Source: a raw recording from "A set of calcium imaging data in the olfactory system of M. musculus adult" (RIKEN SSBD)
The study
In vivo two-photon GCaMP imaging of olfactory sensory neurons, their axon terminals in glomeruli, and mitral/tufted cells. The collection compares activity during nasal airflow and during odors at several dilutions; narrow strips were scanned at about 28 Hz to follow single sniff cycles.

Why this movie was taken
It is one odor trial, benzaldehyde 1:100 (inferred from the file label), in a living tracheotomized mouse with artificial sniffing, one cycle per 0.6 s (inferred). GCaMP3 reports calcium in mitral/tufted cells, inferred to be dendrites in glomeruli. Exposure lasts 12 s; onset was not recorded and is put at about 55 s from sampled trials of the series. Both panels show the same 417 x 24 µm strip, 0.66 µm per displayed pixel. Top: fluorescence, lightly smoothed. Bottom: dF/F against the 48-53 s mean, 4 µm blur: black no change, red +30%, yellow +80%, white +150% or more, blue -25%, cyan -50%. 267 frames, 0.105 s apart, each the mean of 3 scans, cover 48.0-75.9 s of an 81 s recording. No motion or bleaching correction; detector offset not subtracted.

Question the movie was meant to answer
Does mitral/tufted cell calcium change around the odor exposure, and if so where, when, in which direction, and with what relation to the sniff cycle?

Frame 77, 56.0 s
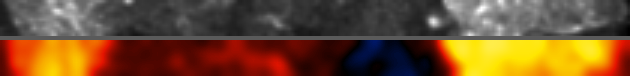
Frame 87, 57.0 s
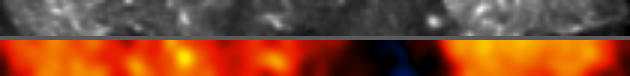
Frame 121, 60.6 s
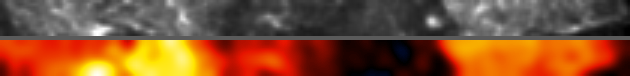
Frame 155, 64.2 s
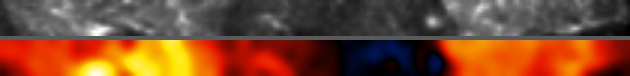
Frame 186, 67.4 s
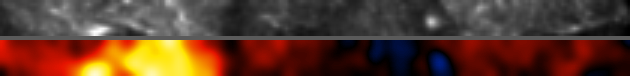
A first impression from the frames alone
An excited patch cycles half a sniff out of step with both strongly driven glomeruli. Seen: the patch is low when its neighbours are high (56.7, 59.1, 63.9, 67.1 s) and high when they are low (57.0, 58.3, 60.0, 63.1 s), with a swing of about 20 percentage points from its first sniffs on. The opposed phase is therefore not built up late by adaptation. Known: mitral cells fire later in the sniff than tufted cells, and inhibition helps set that delay. Inference: the patch may be mitral-dominated or late-input tufts whose calcium is cut by each volley in the neighbours. A fixed input delay of about 0.3 s gives the same picture. The patch is excited and phasically cut at once, which the airflow-plus-odor drive in the background does not predict.

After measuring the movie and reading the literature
Smell-excited patch dips with each odor sniff
In one imaged field of a mouse smelling benzaldehyde, one patch of output-neuron calcium rose slowly, dipped at all 67 odor sniffs scored over four trials while two strongly driven neighbours peaked, and rose further when the odor stopped; what causes the dips is untested.

What cannot be settled comes first. These movies contain no drug, no sensory-axon signal and one sniff period, so the cause of the opposed phase is inferred. The claim covers one patch in one field, over four trials of one odor, presumably in one mouse.

Within those limits the observation is firm. Two strongly driven glomeruli peak nearly together in each 0.6-s sniff. A patch about 70 um wide beside the left one does the opposite: it lies 171 degrees from the right glomerulus, swings by 0.19 dF/F and dips at 67 of 67 odor sniffs over four trials, against 0 of 37 before odor. Nearly all its pixels take part. Lateral motion is below a tenth of a pixel, and averaging three scans does not shift phase; axial motion was not measured. The first reader's claim that the opposition starts with the first sniffs is not shown; it is clear from about 57.2 s.

The reader thought inhibition and a fixed 0.3-s delay indistinguishable. During odor they nearly are, and a delayed copy of the left glomerulus even fits better than a subtracted one in all four trials. The end of the odor separates them. When the neighbours' volley is missing, so is the dip, and the patch rises by 0.31-0.39 while the left, right and middle regions fall. Models fitted during odor and tested afterwards miss by -0.06 (subtracting the right glomerulus) or -0.15 (the left), against -0.32 to -0.49 for delays of 0.20-0.40 s. A pure delay is therefore disfavoured. The weak pre-odor rhythm, nearly in phase with the neighbours, agrees, but it is small and inconsistent.

Several measurements limit the reading. Neighbour strength does not predict dip depth cycle by cycle, and the trial with the largest patch rhythm has the weakest right glomerulus, so a private lateral link is unsupported. The patch ends above its in-odor cycle tops, which needs slower suppression, rebound or a separate off response. Opposition does not continue after odor: 19 of 52 sniffs. Sensory neurons suppressed at each sniff and recovering afterwards would also fit. Mitral identity is untested.

The nearest paper opened, PMC12236928, shows early glomeruli followed by inhibition of later channels. What is left is an excited patch dipping at every sniff and rising at the first omitted one. The probable source, Iwata et al. 2017, known from a citation, could not be read, and its Figure 5 or S5 may show this field. I score it as a new case of a known kind.

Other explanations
1. Peripheral suppression or conduction failure of this glomerulus's sensory neurons at each odor sniff, with recovery at offset (about 20%). For: gives dip, offset rise and long afterresponse without bulb inhibition. Against: overdrive predicts a large first-sniff response; the patch is only 0.06-0.09 at the first odor peak. Not excluded; no sensory-terminal movie.
2. Delayed phasic excitation by 0.28-0.295 s plus a separate slow off response (about 20%). For: fits the in-odor waveform as well or, for the left glomerulus, better. Against: pure delay fails at offset in 4/4 trials and needs a second process to rescue it; the weak pre-odor rhythm shows no such delay. In PMC8059884 glutamate onset latencies relative to the median run -70 to +87 ms (10th-90th percentile), making 0.29 s unusual.
3. Motion, focus, crosstalk or display (under 3%). Against: a check, both panels, sharp borders, 4 trials; axial motion not measured directly.
4. Indicator kinetics alone (under 2%): a first-order filter shifts phase by less than 90 deg (established knowledge) and cannot reverse the offset response.

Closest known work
NEAREST OPENED: PMC12236928 (preprint): early glomeruli excite their mitral/tufted cells, then prolonged odor-evoked inhibition suppresses later inputs. Same: early volley holding down later channels. Differs: passages read show no excited patch dipping at each sniff and rising at offset. Left as new: dips at 67/67 sniffs in one slowly excited patch, with reversal at the first omitted odor sniff in 4/4 trials.
PMC8059884 (opened): glomerulus-specific glutamate timing with slow, facilitating, suppressive and slowly returning responses; latency spread much smaller; no opposed patch in passages read.
PMC10957668 (opened): review; mitral and tufted cells fire at different respiratory phases (citing Fukunaga 2012, Igarashi 2012). Cell types, not neighbouring glomeruli.
PMC6367436 (opened): lateral inhibition depends on a neuron's respiratory phase; optogenetic spots.
PMC5179112 (opened): respiration gates M/T responses; single units.
PMC8127944 (opened): mentions excitatory rebound after inhibition in tufted cells, citing other work.
PMC3610170 (opened): sniff-locked glomerular imaging; no opposed patch in passages read.
Iwata et al. 2017 (not opened): probable source; title alone suggests odor-dependent phase is its subject.

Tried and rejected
Lateral motion and bright-profile flicker. Display scaling: panels agree. Three-scan averaging: simulated, no phase shift. Neuropil spread from neighbours: would have the same sign as they do; border nulls fit cancellation. Private neighbour-to-patch coupling: not supported. Opposition during the first sniffs: too small to say. Opposition after odor: not maintained, 19 of 52. Region 62-80 um excluded because it straddles the border and has little rhythm. Ten searches used; Banerjee 2015 not in the open collection.

